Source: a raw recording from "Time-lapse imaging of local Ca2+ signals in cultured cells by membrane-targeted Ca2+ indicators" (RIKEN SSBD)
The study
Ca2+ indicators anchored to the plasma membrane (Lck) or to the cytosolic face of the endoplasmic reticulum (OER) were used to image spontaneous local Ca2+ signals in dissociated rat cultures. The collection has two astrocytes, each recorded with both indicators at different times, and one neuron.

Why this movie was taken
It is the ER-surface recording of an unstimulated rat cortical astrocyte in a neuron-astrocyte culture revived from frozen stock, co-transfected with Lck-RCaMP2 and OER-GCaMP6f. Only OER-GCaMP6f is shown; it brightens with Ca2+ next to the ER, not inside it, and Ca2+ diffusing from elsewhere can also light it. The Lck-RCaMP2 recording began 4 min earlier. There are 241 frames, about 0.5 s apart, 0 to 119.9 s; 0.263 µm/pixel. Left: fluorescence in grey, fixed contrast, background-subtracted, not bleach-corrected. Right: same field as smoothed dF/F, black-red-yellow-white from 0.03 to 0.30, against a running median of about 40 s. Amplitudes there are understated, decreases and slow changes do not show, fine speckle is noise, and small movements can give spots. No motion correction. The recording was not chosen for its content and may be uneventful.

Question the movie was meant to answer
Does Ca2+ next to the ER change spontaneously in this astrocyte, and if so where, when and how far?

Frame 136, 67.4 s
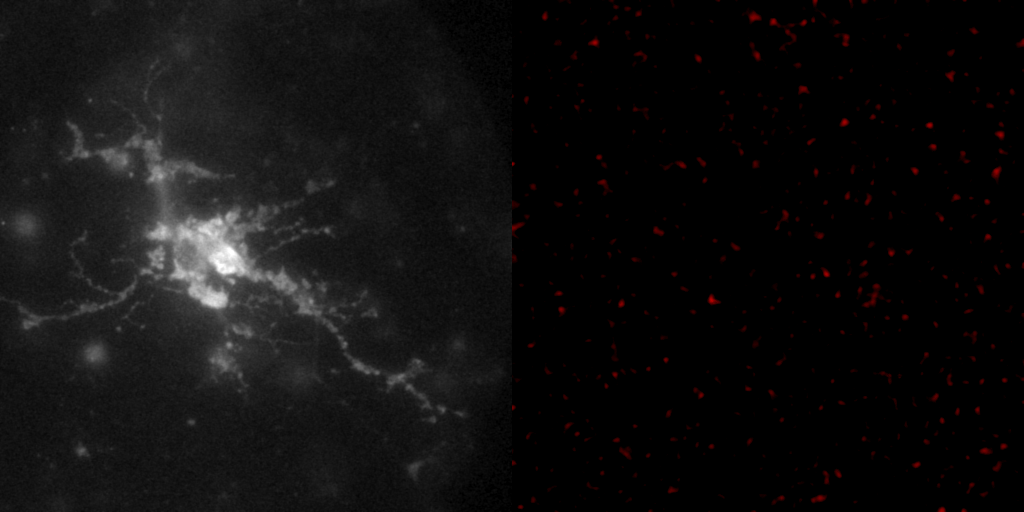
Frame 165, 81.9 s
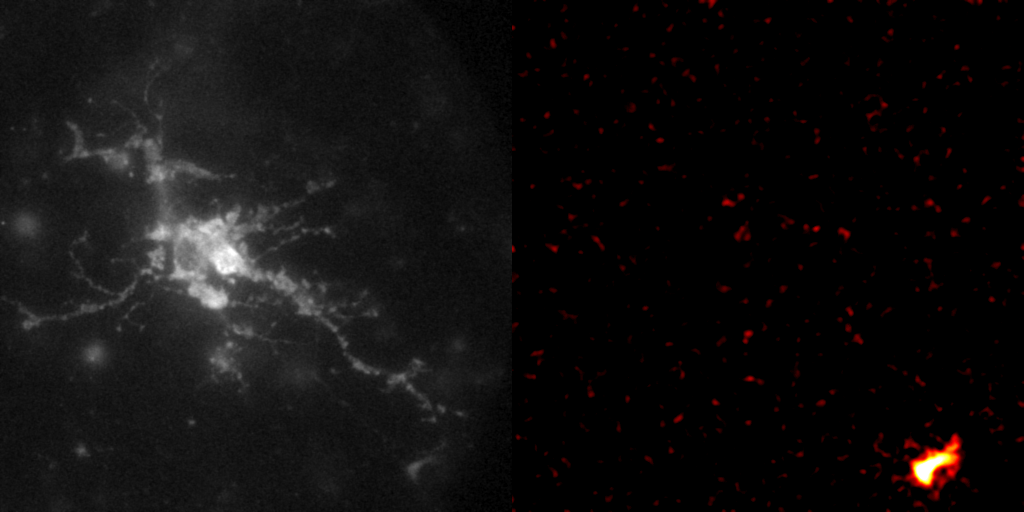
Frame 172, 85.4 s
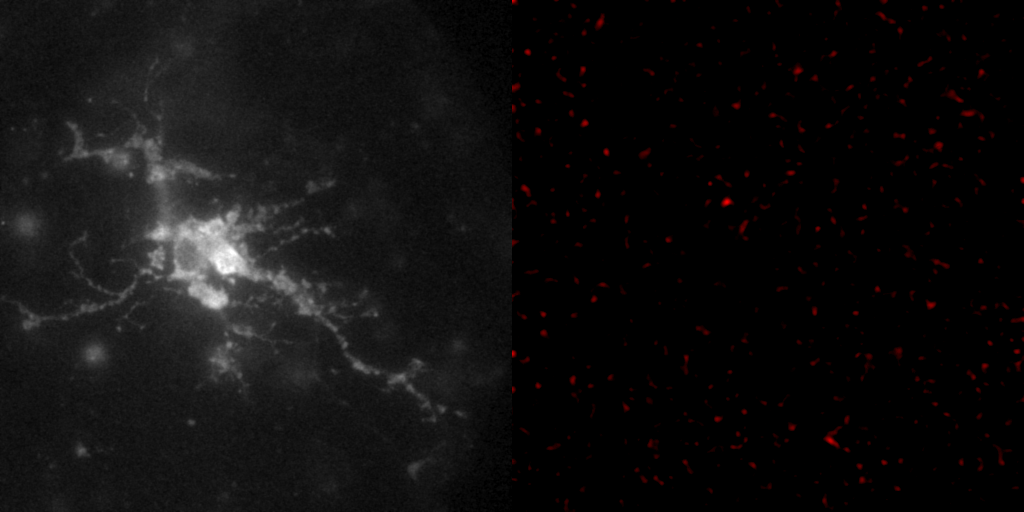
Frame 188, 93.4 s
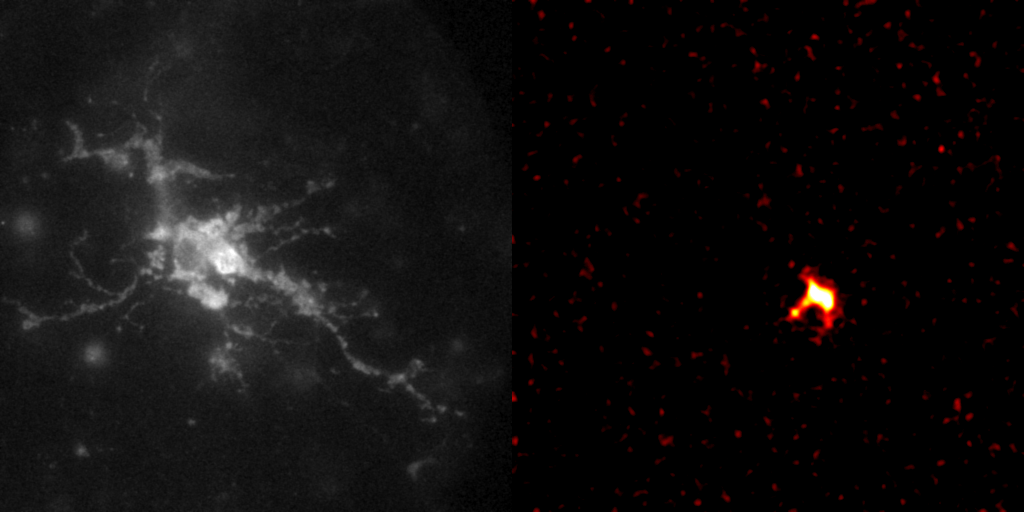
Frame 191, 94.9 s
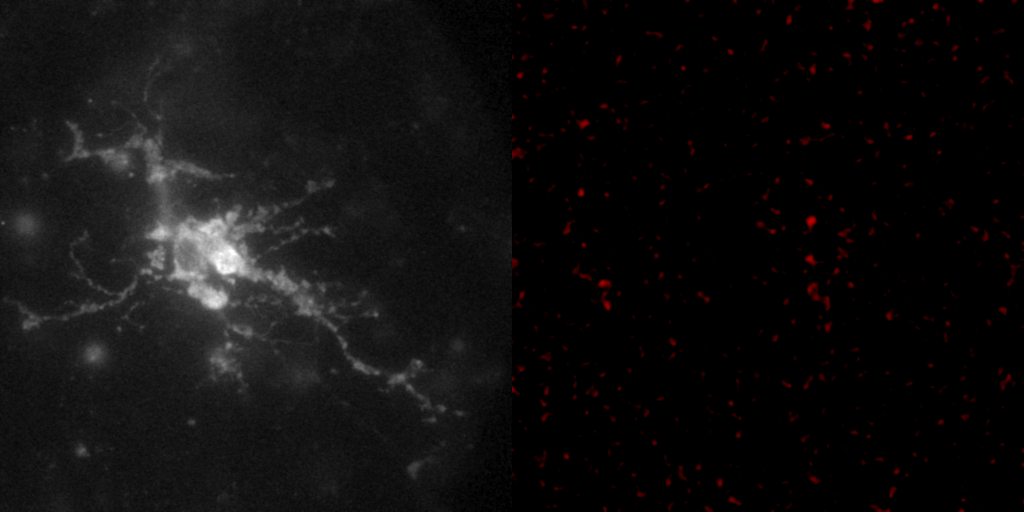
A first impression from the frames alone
Ca2+ next to the ER spreads toward the tips and stops toward the soma in two neighbouring branches. In the frames, the thin process rises in its middle at 60.4 s. By 61.4 s the signal has reached the outer swelling while the middle is already fading. The curved branch rises in its middle stretch at 90.4 s and reaches its tip by 90.9 s. In neither case does a rise enter the stem leading to the soma. Regenerative release should run both ways from its start if the ER is uniform, so something along these branches is probably asymmetric: IP3-receptor clusters, resting Ca2+ or IP3, or dilution in the thicker stem. An alternative is stimuli arriving nearly together along the branch, which would only look like spread. Two cases at 0.5 s sampling are few.

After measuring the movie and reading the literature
Two calcium rises spread outward, fade before junction
In two neighbouring thin branches of one astrocyte, two brief calcium rises beside the internal store began partway along, spread further toward the tips than toward the cell body, and faded before the branches meet; two events in one cell cannot show why.

The claim needs three tests that could not be run: imaging faster than 2 Hz, IP3 uncaging, and receptor staining. Cause is therefore untested. A fourth, equal-distance comparison of the two directions, was run and supports the finding only in part.

An unstimulated rat cortical astrocyte carried a Ca2+ indicator on the cytosolic face of its ER. Two rises in neighbouring thin branches are real. The thin process lights at 15-19 µm from its tip (60.4 s), half a second later at 6-23 µm, and its tip swelling rises at 61.4 s while the middle falls. The curved branch lights at 10-20 µm (90.4 s) and 0-22 µm one frame later. Drift is about 0.05 px. The file's smoothing is too short in time and space to create this.

"Stops toward the soma" is too strong. In 2 of 2 events the front also moves 2.4-3.7 µm somaward, against 9-10 µm outward. At equal distances the two directions match over the first 3 µm, differ at 3-6 µm (z 3.9, 3.7), and are not clearly different further out (2.0, 1.6; -1.1 at 9-12 µm in the thin process). The inner 24-36 µm shows no significant rise, but one below 27% or 44% of the mid-branch change would be missed; the thin event has a weak rise near the junction.

Of four ER events on these paths passing a fixed rule, only these two start mid-branch; one starts at the tip and one sits near the soma. So the outward bias is 2 of 2 in one cell. In the membrane-probe movie of the cell, 5 of 8 multi-frame events go inward, 1 outward and 2 stay. This is weak counter-evidence: three of the five start at the tip, the largest may have two starting ends, and the probe does not report the ER.

Attenuation toward the junction is the most economical account (about 0.5, inferred). Near-simultaneous triggers (0.24) and a lasting ER asymmetry (0.18) remain open.

The record reports none of this and no paper was found. The nearest opened work shows astrocyte events that stay local or spread depending on shaft width, with the same ambiguity (PMC7170846), and distal events that decay before the soma (PMC11089000). What is left as new is small: two ER-surface examples in one cell.

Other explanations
1. Lasting ER asymmetry along the branch (receptor clusters, resting Ca2+ or IP3), about 0.18. For: 2 of 2 mid-branch ER events are larger outward at 3-6 µm (z 3.9, 3.7), and no rule-passing ER event in these branches travels inward by more than 3.1 µm. Against: spread equal at 0-3 µm, and inward travel of 2.4-3.7 µm. Membrane-probe events entering the stem do not test the ER.
2. Near-simultaneous triggers along the branch giving apparent spread, about 0.24. For: curved onset already spans 10 µm in one frame; frame 124 of the membrane movie has two separated active ends; mixed neuron culture; 2 Hz. Against: the thin event is ordered over three frames (mid, outer, tip). Not excluded.
3. Detection limit as sole cause of the apparent stop, about 0.06. For: rises under 27-44% of mid-branch change are invisible at the stem. Against: a full-size one would show, and a stem event at frames 118-119 is detected at z 6.3 by the same measure.
4. Motion, focus, bleaching or processing, <0.02: drift about 0.05 px, no field-wide change, stable to strip width, almost no correlation between frames.

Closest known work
Nearest, PMC7170846 (Arizono 2020, opened passages): astrocyte events in slices at 2 Hz mostly stay in one node, some spread, passage depends on shaft width; the authors raise sequential external activation as an alternative. Same: local spread, geometry, same ambiguity. Different: sub-micron nodes, no ER probe.
PMC11089000 (Rupprecht 2024, opened passages): in vivo, activity on average goes from processes to soma, but some events start distally, decay and fail to reach it. Same: failure before the soma. Different: seconds timescale, no ER probe, average direction inward.
PMC6284150 (opened passages): model in which enough Ca2+ must diffuse in for the soma to spike, and a larger volume ratio lowers that. Same: dilution. Different: a model.
PMC6726244 (opened passages): model of receptor clustering and co-localised sources; 1 µm process, no direction.
PMC7068654 (opening only): resting Ca2+ sets signal scale. PMC11649242 (opening only): spatial threshold for a whole-cell surge.
Left as new: one cell's two ER-surface examples with a larger outward reach at 3-6 µm.

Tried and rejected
Strict one-way spread: rejected. Full-size stem rise hidden by brightness: rejected; a small one is not. Motion, focus, bleaching: rejected. Processing: grey-panel noise correlates 0.05 between consecutive frames and 0.06 at 3 px (0.8 µm), so temporal or spatial smoothing in the file cannot make 0.5-1 s delays or 10 µm spread; my 4 px profile smoothing blurs edges by about 1 µm, but unsmoothed 19-22.5 µm bins also rise. Withdrawn from my first version: that other events in these branches show there is no fixed direction. ER frame 103 moves inward only 0.8 µm, 129-130 fails the fixed rule, and membrane frame 124 may be two-ended. Large ER events elsewhere (164-167, 188-190) barely move, uninformative. Thresholded extents in a check were too noisy and were replaced.

